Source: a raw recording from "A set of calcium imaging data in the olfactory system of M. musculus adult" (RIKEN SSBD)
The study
The authors use in vivo two-photon GCaMP imaging at several levels of the adult mouse olfactory system, comparing activity during nasal airflow (natural breathing, artificial sniffing or continuous flow) and during odors at several dilutions.

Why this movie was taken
It is one trial of a concentration series with valeraldehyde, benzaldehyde and blank trials; here benzaldehyde 1:900 (inferred from the file label). The living mouse is tracheotomized, with artificial sniffing, one cycle per 0.6 s (inferred). GCaMP3 (brighter when calcium rises) reports mitral/tufted cells, inferred to be their dendrites in glomeruli. Both panels show the same 509 x 24 µm strip, 0.66 µm per pixel. Top: fluorescence in gray. Bottom: dF/F against the mean of 48-53 s: black no change, red +30%, yellow +80%, white +150% or more, blue -25%, cyan -50%. There are 207 frames, 0.106 s apart, each the mean of 3 scans, from 48.0 to 69.8 s of a 73 s recording. Stimulus times are not recorded; onset at about 55 s is inferred from sampled trials of the series, and odor offset is not given. There is no motion or bleaching correction, the detector offset is not subtracted, and the dF/F is blurred by 4 µm.

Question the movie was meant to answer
Does mitral/tufted fluorescence change during the odor trial, where along the strip, in which direction, and how does it relate in time to the sniff cycle?

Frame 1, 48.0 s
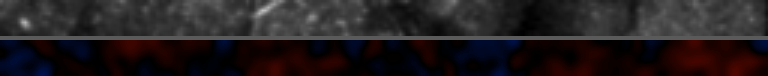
This strip probably crosses several glomeruli of the olfactory bulb, where axons of sensory neurons sharing one odorant receptor excite the apical dendritic tufts of mitral and tufted cells. Periglomerular and granule interneurons restrain these output cells, so an odor can raise calcium in some glomeruli and lower it in others. In other work, airflow alone can also drive sensory neurons, partly through their mechanical sensitivity, giving mitral/tufted cells a sniff-locked rhythm even without odor. Here a pump draws air through the nose every 0.6 s, independently of the tracheotomized animal's breathing, and the trial asks what benzaldehyde adds to or takes away from that drive.

At this moment the dendrites are within the baseline period, before the inferred odor onset. GCaMP3 outlines patches of finely textured neuropil, one crossed by a thin, bright process that is probably a dendrite, with dim gaps that may be vessels or tissue between glomeruli. Calcium signal sits modestly above its baseline mean in several patches, most clearly at the far end from the small bright spot, and slightly below it in others. This could be a phase of the sniff rhythm, ongoing activity or noise; one frame cannot separate them.

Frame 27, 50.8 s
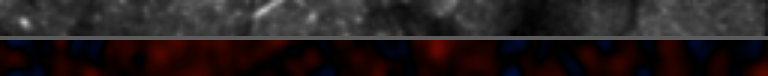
The mitral/tufted dendrites are in their pre-odor state but not quiet: their calcium beats with the airflow. In the patch crossed by the bright process, the long patch beside it and the narrow textured patch before the wide dim gap, calcium is high near 48.4, 49.1, 49.7 and 50.3 s and low near 48.2, 48.7, 49.4, 50.0 and 50.6 s. These swings of roughly 5-8% either side of the mean repeat every 0.6 s, the period of the pump. By 50.8 s the next rise has begun.

Such a shared beat fits sensory neurons driven by each sniff of clean air; in other work, sensory axon terminals and tufted cells lock to sniffing without odor (PMC7378796). The patches peak almost together. The far end beats only by about 2%, slightly later, so its airflow drive is probably weaker or its inhibition stronger. Pump-timed tissue motion could produce part of so small a rhythm. Odor effects must exceed these swings or break their regularity.

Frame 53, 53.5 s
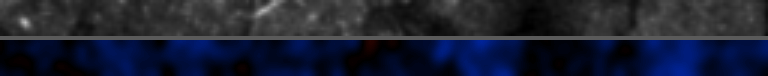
The mitral/tufted dendrites are still before the inferred odor onset and keep their sniff beat without a lasting response. In the bright-process patch, its long neighbour and the narrow textured patch, calcium is high near 50.9, 51.5, 52.1, 52.7 and 53.3 s and low near 51.2, 51.7, 52.4, 53.0 and 53.5 s. Each high follows the last by one 0.6 s sniff, so airflow-driven input is the likeliest source.

The far end adds a slower swing of its own. It stands about 10% above baseline at 51.0 and 51.5 s, when the others are respectively falling from and at a high, then sinks to about 7% below by 52.4 s and stays low while the narrow textured patch rises at 52.6 s. A single brightness change across the strip cannot produce opposite signs, so ongoing activity or local inhibition probably differs there, although tissue motion could contribute. The dip across almost the whole strip at 53.5 s falls at the low phase of the beat and before the inferred odor onset, so it should not be read as odor suppression.

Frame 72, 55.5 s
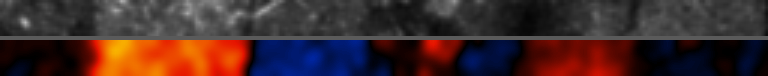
A strong, patch-specific excitation has now begun in the mitral/tufted dendrites, close to the inferred odor onset. Between 55.4 and 55.5 s, calcium signal jumps from near baseline to roughly 35-55% above throughout the patch next to the bright-process patch, far above the earlier fluctuations. The response stops sharply at the patch's edges and spans about 100 µm, as expected of one glomerulus whose sensory neurons respond to benzaldehyde. A small structure bordering the narrow textured patch and the patch beyond the wide dim gap rise more weakly, by about 15%, while the far end stays near baseline. A focus shift would hardly be so selective.

The patch containing the bright process is about 10% below baseline at the same moment. Interneurons driven by the active neighbour could be inhibiting it, but similar dips came at 53.0, 53.6 and 54.2 s, at the low phase of the beat. The sniff highs continued at 53.9, 54.5 and 55.1 s, so the next is due near 55.7 s; suppression needs to outlast that before it is convincing.

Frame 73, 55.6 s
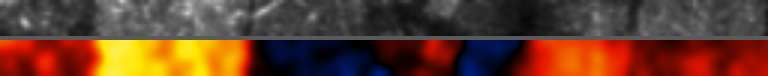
Mitral/tufted excitation is still building and now involves more of the strip, though unequally. In one 0.1 s step the strong glomerulus climbs to roughly 60-90% above baseline, and the patch beyond the wide dim gap rises to about 40%. The area around the small bright spot, flat a moment ago, reaches about 20%, and the far end about 15-20%, already more than any of its pre-odor swings.

This order would fit sensory neurons of different benzaldehyde sensitivity, with the best-matched receptor driving its glomerulus first and weaker inputs crossing threshold later in the sniff. GCaMP3's slow rise blurs such latencies.

The bright-process patch stays unexcited, although it borders the strongest responder, so stray light or a general brightening cannot explain the pattern. Its dip has become shallower, but its airflow beat was due to lift it now, so this does not yet speak for or against inhibition from its neighbour.

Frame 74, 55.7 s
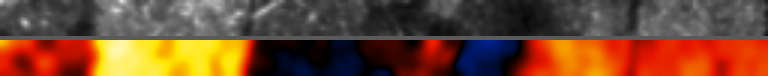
The far-end mitral/tufted dendrites have now joined the response. Their calcium signal climbs within one 0.1 s step from about 15-20% to 30-40% above baseline, almost evenly across the patch. They lag the neighbouring patch beyond the wide dim gap, which stands near 50%. This lag across the thin dark boundary suggests a separate glomerulus with weaker or later sensory drive.

The strongest glomerulus is still climbing, to about 70-110%, but more slowly than at its start, while the area around the small bright spot holds near 25%. Activation does not travel along the strip: it skips the bright-process patch and the narrow textured patch, as parallel input from differently tuned sensory neurons would.

These two patches miss their airflow beat. At this phase every earlier sniff had lifted the bright-process patch 5-11% above its mean, but now it only returns to baseline, and the narrow patch stays about 6% below. Inhibition from the active glomeruli or silenced sensory input could remove the beat. One missed sniff is a first hint.

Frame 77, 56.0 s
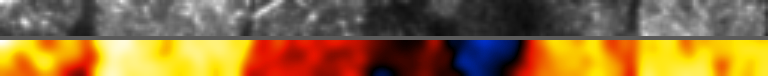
The odor response now comes in a second step, probably because the next sniff has delivered more benzaldehyde. Mitral/tufted calcium levels off until 55.9 s. Within one 0.1 s step it then leaps to roughly 80% above baseline at the far end and 65-70% around the small bright spot and beyond the wide dim gap. This comes about 0.6 s after the first jump, matching one sniff.

The strongest glomerulus gains little, staying near 80-120%; its drive, or GCaMP3's slow decay summing across sniffs, may be levelling it off.

The bright-process patch, mildly below baseline until 55.9 s, jumps to about 25%, above any of its pre-odor sniff highs. My earlier description of it as unexcited therefore held only for the first sniff. The narrow textured patch before the wide dim gap does not join, so the illumination did not simply brighten. It lies about 9% below baseline and has had no sniff high since the odor response began, so this odor is probably suppressing its airflow-driven activity, through inhibition or quieted sensory neurons.

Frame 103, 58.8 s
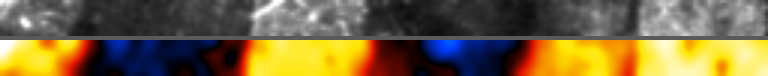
The benzaldehyde response has changed hands: the first and strongest glomerulus shuts down while its neighbours are driven afresh by every sniff. Its mitral/tufted calcium holds near 100% above baseline until 56.5 s, then falls to about 57% by 57.0 s, 25% by 57.8 s and slightly below baseline by 58.8 s, with little sniff beat on the way down. The bright-process glomerulus does the reverse, peaking at about 75% at 56.3 s, 100% at 56.8 s and 115% at 57.4 and 58.0 s. Between sniffs it drops to 45-60%. The other responders pulse with it every 0.6 s, and those around the bright spot and beyond the gap peak slightly earlier, by less than 0.1 s. Odor is therefore still arriving, so odor offset or focus loss cannot easily explain the collapse.

Sensitive sensory neurons may adapt or stop firing under strong drive, or interneurons may inhibit their terminals or the dendrites. GCaMP3's slow decay would stretch an abrupt stop into this decline.

The narrow textured patch stays about 5-10% below baseline with its beat almost abolished. The beat's loss while the pump keeps running favours true suppression over tissue motion, and shows that little of its earlier rhythm was motion.

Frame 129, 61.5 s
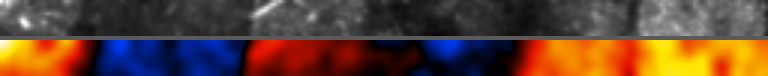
The excited mitral/tufted dendrites follow a shared, regular sniff drive, while the first responder sinks further below its starting level. The bright-process glomerulus peaks near 59.2, 59.9, 60.5 and 61.0 s, at about 107% falling to 91% above baseline, and empties to about 50-60% between sniffs. The other responders pulse with it but keep more calcium in their troughs. After the 61.0 s peak the bright-process glomerulus falls to 15-20% by 61.5 s, far below any trough since its response was established, just when the next pulse was due. The area around the bright spot and the patch beyond the gap make only a small shoulder. The odor may be ending, or this glomerulus may be losing its input first, through inhibition or failing sensory neurons. A recovery at the next sniff would argue against both.

The first responder slides slowly from about baseline to 11% below and shows almost no sniff beat. It has probably lost its airflow-driven activity too, through silenced sensory neurons or lateral inhibition; bleaching may add a little. The narrow textured patch likewise stays low and almost without rhythm until the very end of this interval.

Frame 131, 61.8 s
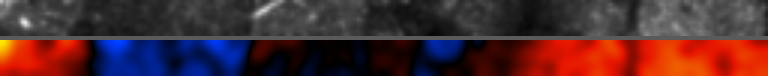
The excited mitral/tufted dendrites are losing their drive together, while the airflow beat returns to a glomerulus that odor had silenced. Between 61.5 and 61.8 s, calcium falls steadily from about 65% to 35% above baseline at the far end, and from about 55% to 30% beyond the wide dim gap and around the small bright spot. The bright-process glomerulus drops from 15-20% to roughly baseline. The sniff due near 61.6 s lifts none of them. Yet the narrow textured patch, held about 5-10% below baseline throughout the response, rises to about 5% above at 61.7-61.8 s. The pump is therefore probably still delivering air, which favours odor ending over missing sniffs. A fall over a few tenths of a second would suit GCaMP3 decaying after input stops; the bright-process glomerulus started from a lower trough, so inhibition or failing sensory input may have cut it short.

The first responder stays about 12% below baseline without deepening, so a general dimming or focus shift is unlikely. Its suppression has not lifted as its neighbour quiets, although 0.3 s is a short test.

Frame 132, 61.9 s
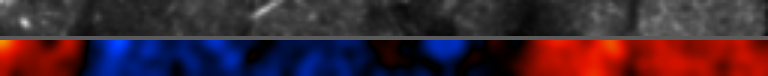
The bright-process glomerulus now passes through its resting level instead of settling there. Calcium in its mitral/tufted dendrites slips from near baseline to roughly 5-12% below across most of the patch, continuing the fall from its 61.0 s peak. GCaMP3 decay after odor input ends can return the signal to baseline but not carry it lower, so these dendrites may also be losing airflow-driven activity, through inhibition or silenced sensory neurons. This resembles the first responder's earlier course, only later. However, pre-odor troughs also dipped 5-8% below the mean, so suppression must outlast a sniff to be convincing.

The other responders keep declining, to about 20% above baseline at the far end and around the small bright spot and 28% beyond the gap. None has rebounded 0.9 s after the last sniff peak, which strengthens the case for odor ending. The narrow textured patch, which just rose, falls back toward baseline, as a brief sniff response would. The first responder hardly changes, so general dimming is unlikely, and it stays suppressed even with its neighbour no longer excited, which weakens that neighbour as the source of inhibition.

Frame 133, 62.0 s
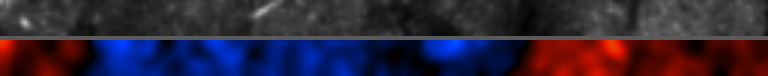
The mitral/tufted dendrites keep losing excitation, but each glomerulus at its own pace. Calcium at the far end more than halves in one 0.1 s step, from about 22% to 9% above baseline, and the area around the small bright spot falls similarly. The patch beyond the wide dim gap holds near 20%. This split across the thin dark boundary again suggests separate glomeruli, with drive now outlasting in the neighbour that also rose first.

Such a quick halving is probably fast for GCaMP3 decay toward baseline alone, so the far end may be heading below it through inhibition or loss of airflow drive, although noise could exaggerate one step.

The bright-process glomerulus deepens to about 10-15% below baseline, matching the first responder, which hardly changes. The narrow textured patch reaches the low phase of its returning beat, about 7% below. About 1.0 s after the last sniff peak none of the odor-excited glomeruli has rebounded, so odor ending remains the likeliest shared cause.

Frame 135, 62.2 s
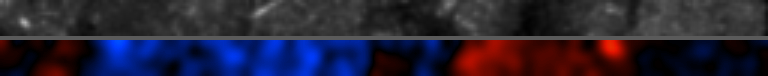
One small group of mitral/tufted dendrites is regaining activity while the odor-excited glomeruli fade. In the narrow textured patch before the wide dim gap, calcium climbs in two 0.1 s steps from about 5-12% below baseline to 10-20% above. This is probably the second beat of its returning airflow drive, half a second after the small rise at 61.7 s and still climbing, and it already exceeds nearly all pre-odor highs, so rebound from inhibition may add to it. The whole patch rises while its fine texture stays in place, so tissue motion is a weak explanation.

The far end slips to roughly baseline, as its fast fall suggested, though it must go lower and stay there to count as suppression. Its neighbour fades to about 10%, apart from one small spot that remains near 40%.

The bright-process glomerulus and the first responder both stay 10-15% below baseline. The return of airflow input has therefore not yet lifted either of them.

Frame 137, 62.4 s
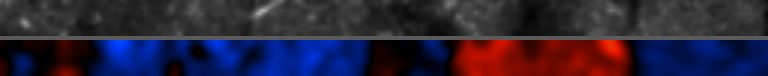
Mitral/tufted activity is recovering in one part of the strip while the far end sinks. The narrow textured patch rises further, to about 27% above baseline at 62.3 s, then eases to about 20% at 62.4 s. That peak falls one sniff cycle after its small rise at 61.7 s, so returning sniff-timed input is likely. Its height, about twice or more the usual pre-odor high, suggests rebound or release from inhibition as well.

The patch before the thin dark boundary turns upward one step later, to about 18%, ending its fade for now. This could be a delayed sniff response or residual odor, but one step is little evidence.

Across that boundary, the far-end dendrites fall to about 8% below baseline, almost evenly. Such opposite changes in adjacent glomeruli favour local inhibition or lost sensory drive over general dimming, though this must still outlast a sniff. The first responder and bright-process glomerulus stay suppressed, so any returning input is not reaching them effectively.

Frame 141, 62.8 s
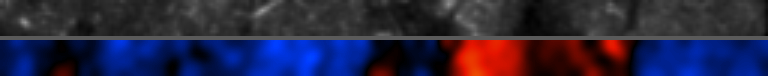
Airflow-driven input has returned to the narrow textured patch, whose mitral/tufted dendrites now complete another cycle. Their calcium falls from about 20% above baseline to 7% at 62.6 s, then climbs to 30% by 62.8 s, roughly one sniff after the 62.3 s peak. The rise fills the patch and its fine texture does not shift sideways, so pump-timed tissue motion is at most a small part.

The patch before the thin dark boundary peaks later, near 62.5 s, and fades as its neighbour rises, apart from a persistent small spot. This suggests a different sensory latency, local inhibition, or residual odor fading unevenly.

The far end and bright-process glomeruli deepen to about 13% and 18% below baseline. Both have now stayed low for at least a full sniff, so post-odor suppression is more convincing. The first responder lifts slightly, from about 12% to 6% below, only around 62.6 s, when the narrow patch is at its low. Before odor these two glomeruli rose together, so this is worth following.

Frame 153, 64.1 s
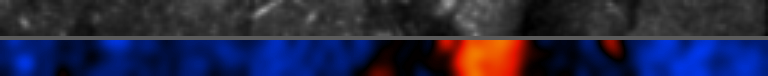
The mitral/tufted dendrites have settled into a post-odor state in which the sniff beat returns to some glomeruli, and returns upside down in one. In the narrow textured patch, calcium is high at 62.9, 63.5 and 64.1 s, one sniff apart and in step with its pre-odor beat. The first responder does the opposite, reaching about 5% above baseline at 63.2 and 63.8 s and dipping to about 8-10% below at 63.6 and 64.1 s. Before odor these two peaked together, so the first responder has shifted by half a cycle. It now dips when airflow excites its neighbour.

This beat therefore does not show that its excitatory sensory drive has returned. Sniff-timed inhibition of ongoing activity could invert it; in other work, some mitral/tufted cells are suppressed by each inhalation of clean air (PMC6597857). Delayed sensory input, or air clearing residual odor from its sensory neurons, could also do so. The same pump gave no reversal before, which argues against motion.

The narrow patch stays above baseline even in its trough and now reaches about 43%, so rebound, disinhibition or late odor input is likely. The patch before the thin dark boundary fades to baseline. The far-end and bright-process glomeruli stay about 15% low with little rhythm.

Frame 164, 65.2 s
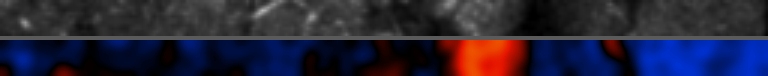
The first responder's mitral/tufted dendrites are regaining activity, but with an inverted sniff rhythm. Their calcium reaches about 4% above baseline at 64.4 s, dips to 8% below at 64.7 s, then reaches roughly 11% above across most of the glomerulus at 65.0 s before falling again. The highs exceed those before odor, so resting activity is recovering as sensory neurons recover or inhibition wanes. Yet each high falls where its pre-odor beat was low.

The narrow textured patch keeps its original phase, high at 64.1, 64.7 and 65.2 s and low in between. The first responder still dips at each of these highs, as it would if sniff-timed inhibition, rather than excitation, now shaped its beat; late sensory input is the alternative. The narrow patch's peaks reach about 35%, and its 65.0 s trough falls to about 15%, so its elevation may be starting to ease.

The bright-process glomerulus stays low but becomes shallower, at about 5% below baseline, at 64.7 and 65.2 s, near the narrow patch's highs. It is thus recovering its rhythm close to its pre-odor phase. The far-end dendrites remain about 15% below baseline with almost no rhythm. Recovery is glomerulus-specific, which bleaching alone cannot explain.

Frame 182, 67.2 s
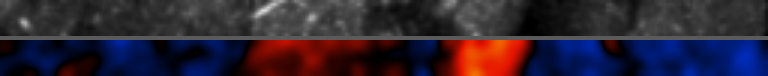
Airflow rhythm has now returned to the bright-process glomerulus, so its post-odor suppression is lifting. Calcium in its mitral/tufted dendrites swings from about 11% below baseline at 65.6 s to just above baseline at 65.9 s, then to roughly 7% above at 66.5 s and 11% at 67.2 s. The intervening troughs become shallower too, so both input and resting activity are probably recovering.

Its highs nearly coincide with those of the narrow textured patch, as before odor, while the first responder peaks half a sniff apart, at 65.6, 66.2 and 66.8 s. All three beat together before odor, so this alternation is not a fixed difference in sensory latency. Odor has reversed the first responder's timing, through sniff-timed inhibition, delayed sensory input or lingering odor. Pump-timed focus shifts fit poorly, because the same pump once moved all three in step.

The narrow patch still peaks near 35-40%, with troughs of about 8-16%, so its sniff-locked drive persists and stays larger than before odor. The far-end dendrites ease from about 16% to 11% below baseline with little rhythm, so recovery there has barely begun.

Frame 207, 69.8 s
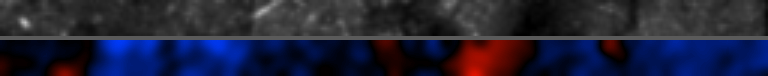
The first responder is losing activity again, so the recovery I read at 65.2 s did not last. Calcium in its mitral/tufted dendrites is near baseline at 68.0 s, then falls to about 5% below at 68.5 s and 12-13% below by 69.8 s. These frames allow comparison at similar sniff phases: it is lower at 69.0, 69.4 and 69.8 s than three cycles earlier, so this is not just a trough. Its inverted beat shrinks to almost nothing at the same time. Renewed inhibition or weakening sensory drive could explain both, and the cause is open. General dimming or bleaching is unlikely, because its neighbours keep their levels.

The narrow textured patch still pulses, near 38% at 67.6 and 69.5 s and 13-16% at 68.0 and 69.8 s. The bright-process glomerulus pulses with it, from about 4% below baseline to 11-15% above, at least as strongly as before odor, so its airflow drive has recovered. The far end becomes shallower, reaching about 6% below baseline at 69.0 s, but is still about 10% low at 69.8 s, so its suppression has eased and outlasts this movie.

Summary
Sensory axons sharing one odorant receptor excite mitral/tufted dendrites within a glomerulus, while local interneurons can restrain them. Before odor, most patches beat together by a few percent every 0.6 s, with the pump. At 55.5 s the first responder jumped, followed within 0.2 s by the patches beyond the gap and around the small bright spot. A second step at 56.0 s, one sniff later, also recruited the bright-process glomerulus. Four glomeruli then pulsed with every sniff, peaking near 90-130% above baseline. The first responder instead collapsed from 56.5 s and was below baseline, almost without a beat, by 58.8 s. The narrow textured patch lost its beat from the first odor sniff. After the 61.0 s pulse the excited glomeruli lost their drive together, probably because odor ended, and the narrow patch's beat returned at 61.7 s, soon enlarged. The far end stayed suppressed, and the bright-process glomerulus regained its rhythm by about 66.5 s. The first responder recovered briefly around 65 s with an inverted beat, then sank again.

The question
The movie answers most of it. Fluorescence changes strongly during the odor trial: increases fill distinct, glomerulus-like patches (55.5-61.5 s). Decreases appear in the narrow patch during odor, in the first responder after its early excitation, and at the far end and in the bright-process glomerulus afterwards. The sniff period is clear before and during odor and, in some glomeruli, after it. The sniff-averaged far-end and bright-spot responses exceed those in the blank trial by several fold. The blank still shows rises of about 10-20% in some patches from about 56 to 61.5 s, so its stimulus line was not fully silent. Absolute phase remains unknown without an airflow trace, and the cause of the decreases is unsettled. GCaMP3 blurs sub-sniff timing.

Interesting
1. The first responder fails while its neighbours stay excited. At benzaldehyde 1:300 it also rises first to about 100% but halves sooner, about 1.3 s after onset instead of 1.8 s. This fits overdriven sensory neurons or stronger inhibition. The collapse is clear; its cause is not. Imaging sensory axon terminals and mitral/tufted dendrites together, with GABA receptors blocked, would separate these.

2. The narrow patch loses its beat during odor and beats larger afterwards, with a raised mean. The 1:300 trial repeats both and the blank shows no lasting rise, so chance focus drift is unlikely. Rebound, disinhibition or late odor input remain possible; terminal imaging would help.

3. Odor reverses the first responder's sniff phase. It peaks with the narrow patch before odor and half a cycle away from about 62.6 to 67 s. It also reverses at 1:300, but keeps its phase in the blank, so a fixed latency or pump motion cannot explain it. Sniff-timed inhibition, delayed input or residual odor could. Recording airflow, changing the sniff period and using a faster indicator would help.

